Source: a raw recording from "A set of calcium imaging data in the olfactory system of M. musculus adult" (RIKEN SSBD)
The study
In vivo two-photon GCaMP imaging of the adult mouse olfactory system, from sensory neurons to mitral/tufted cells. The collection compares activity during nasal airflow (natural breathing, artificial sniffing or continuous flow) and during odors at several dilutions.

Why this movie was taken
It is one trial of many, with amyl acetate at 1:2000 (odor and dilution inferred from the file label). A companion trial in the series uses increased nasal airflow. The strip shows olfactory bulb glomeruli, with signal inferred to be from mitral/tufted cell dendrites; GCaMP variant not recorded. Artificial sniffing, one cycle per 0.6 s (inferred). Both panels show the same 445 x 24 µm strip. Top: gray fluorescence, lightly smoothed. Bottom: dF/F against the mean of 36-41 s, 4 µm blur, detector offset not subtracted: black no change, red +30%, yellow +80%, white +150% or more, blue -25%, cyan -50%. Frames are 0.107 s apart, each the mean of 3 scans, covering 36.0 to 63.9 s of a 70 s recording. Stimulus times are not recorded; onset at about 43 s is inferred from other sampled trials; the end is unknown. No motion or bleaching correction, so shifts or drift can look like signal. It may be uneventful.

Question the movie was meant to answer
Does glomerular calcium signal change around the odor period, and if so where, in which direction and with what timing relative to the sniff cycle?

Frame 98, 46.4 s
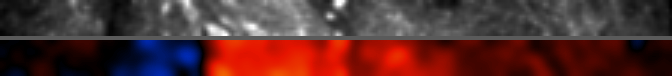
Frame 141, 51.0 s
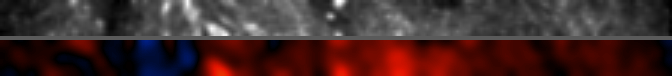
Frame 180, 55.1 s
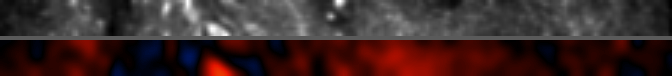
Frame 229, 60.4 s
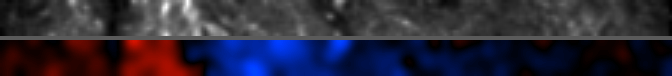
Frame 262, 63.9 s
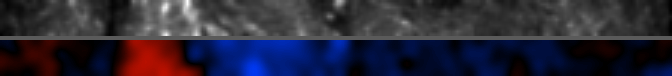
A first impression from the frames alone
Odor gradually advances the sniff phase of an excited glomerulus while its response amplitude is falling. Measured in the notes: the far side's lag behind the patch is about 65 ms before odor, about 35 ms at 44.5-47 s, under 10 ms at 47.5-55 s, and 60-70 ms afterwards. The advance grows as mean calcium declines and persists at 51-55 s near baseline, so timing and amplitude separate. The increased-airflow trial kept a 59-66 ms lag. Inference: odor current may bring sensory neurons to threshold earlier in each inhalation, so phase could still report odor after adaptation has removed most of the amplitude signal. Caution: the patch is itself mildly suppressed and could have been delayed, which would also shrink the lag. A changed waveform could mimic a shift too.

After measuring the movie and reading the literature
Odor gradually makes one glomerulus brighten earlier each sniff
In one odor recording from one mouse, the calcium rhythm of one odor-excited patch of the olfactory bulb moved up to about 60 milliseconds earlier in each sniff, building up over about seven seconds while average brightness fell, and returned to its usual timing when the smell ended.

This rests on one odor trial of one strip; there was no second odor trial and no pump trace, so replication is untested.

Glomeruli of the olfactory bulb brighten with each sniff even without odor. Here the artificial sniff runs at a steady 1.665 Hz, and the odor and airflow files agree to 0.02%, so the missing pump clock can be replaced by an inferred one to ask which region moved.

Before odor, the glomerulus beyond the bright profiles lags the patch before them by about 60 ms. The lag falls to 30, 6, -20 and -3 ms through the odor period and returns to 57-60 ms afterwards. On the inferred clock the far glomerulus itself advances 16, 39, 61 and 47 ms, in 9 of 9 odor blocks and 7 of 7 columns. The patch and near end are slightly delayed instead (0 of 6 and 0 of 10 columns earlier). With increased airflow 0 of 7 far columns advance. Detrending, slow-trend leakage and motion do not account for it. The observation is confirmed.

The build-up is moderately supported. All 7 far columns are earlier at 50-52.5 s than at 44.5-47 s, and an immediate step with matched noise never reproduced this in 400 runs. The slope is -8.2 ms/s to 51.5 s (6 blocks, p=0.006) but only -3.3 ms/s over the whole odor period (p=0.049), because the advance eases after 51 s. The three other advancing regions show no significant slope. Trough and rise move first and the peak last, so slowing of the indicator at high calcium might hide part of an immediate advance; the equally bright neighbour, already about 50 ms early, argues against that as the whole story.

The interpretation needs correction. The far glomerulus looks back at baseline by 55 s, but after odor it falls about 0.4 F0 further. Odor drive was thus probably still present, on a sunken floor, and sniff modulation hardly fell. Phase separates from mean level; this movie does not show phase reporting odor after the response has gone. A simpler account, inferred from the vector analysis, is a weakening airflow-driven rhythm and a growing, earlier odor-driven one. A changing mixture of cells is not excluded, and a receptor-threshold mechanism is untested.

Odor-evoked phase shifts with airflow-invariant phase are, from memory, the headline of Iwata et al. 2017, the likely source, which could not be opened. The nearest paper opened, PMC4672005, finds that adaptation delays excitatory responses, the opposite sign. What may be new is a slow advance in one glomerulus. Replicate amyl acetate trials and dilutions would decide it.

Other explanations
1. The patch was delayed, not the far side advanced. Patch +13 ms against far up to -61 ms on the clock; it contributes about a fifth of the lag change. The clock is itself fitted to the patch before and after odor, but near-end phase also returns to within about 10 ms after odor and other clock values leave the far advance. 5%.
2. Detrending, motion or noise artefact. Against: leakage simulation, motion, columns and airflow control. 3%.
3. An immediate neural advance partly masked at first by calcium/GCaMP slowing or saturation at high mean. For: trough and rise move before the peak; modulation/mean is lowest at 44.5-47 s (0.067). Against: mid, with the same mean rise (1.62 F0), is already about 50 ms early then. The step simulation excludes a plain step plus noise, not this version. 20%.
4. Change of mixture within the region: early-firing (for example tufted) dendrites or neuropil come to dominate as late ones adapt or are inhibited. Cannot be resolved in glomerular averages; overlaps with the preferred account. 12%.
5. Odor delivery itself changes nasal airflow. Could explain the patch and near-end delays, which also occur with airflow, but has the wrong sign for the far side.

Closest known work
Nearest opened: PMC4672005, mitral/tufted spikes in awake mice, first versus seventh sniff of odor; adaptation lowers amplitude and delays excitatory responses (median delays 15-24 ms for sharp ones). Same question, opposite sign. What is left as new is an advance that builds up while the mean falls, in 1 glomerulus of 1 trial.
Iwata et al. 2017 (no PMC copy found, not opened): from memory, the same odor phase shift; a gradual drift would differ from its emphasis on stability.
PMC8059884 (opened): glutamate input to mitral/tufted glomeruli facilitates, adapts or is suppressed over successive inhalations; no progressive phase advance in the passages read.
PMC7378796 (opened): sniff-locking; describes Iwata et al. as finding a phase advance with increased artificial airflow frequency, and a 75-100 ms calcium delay relative to spikes. Concerns baseline sniffing.
PMC8369031 (opened): review; preferred mitral/tufted phase shifts with inhalation frequency, and sniff-related changes can act over several seconds; no odor-period advance in the passages read.

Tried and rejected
Patch-only delay: rejected on the recovered clock. Trend leakage: 4 ms or less. Motion: sniff-locked 0.12 px or less (the first attempt, in a check, crashed on an unsupported option). Immediate 50 ms step plus noise: 0 of 400 runs match. Advance everywhere: rejected, x=200-220 and 440-460 scarcely move and patch and near end are delayed. Build-up as a general feature of the advancing regions: not supported, significant in far only. Return of phase after odor is clear for far, but not for mid and x=325-348, whose post-odor blocks scatter from +27 to -75 ms at weak modulation. Ten searches did not find the source paper or a progressive odor-period phase advance.

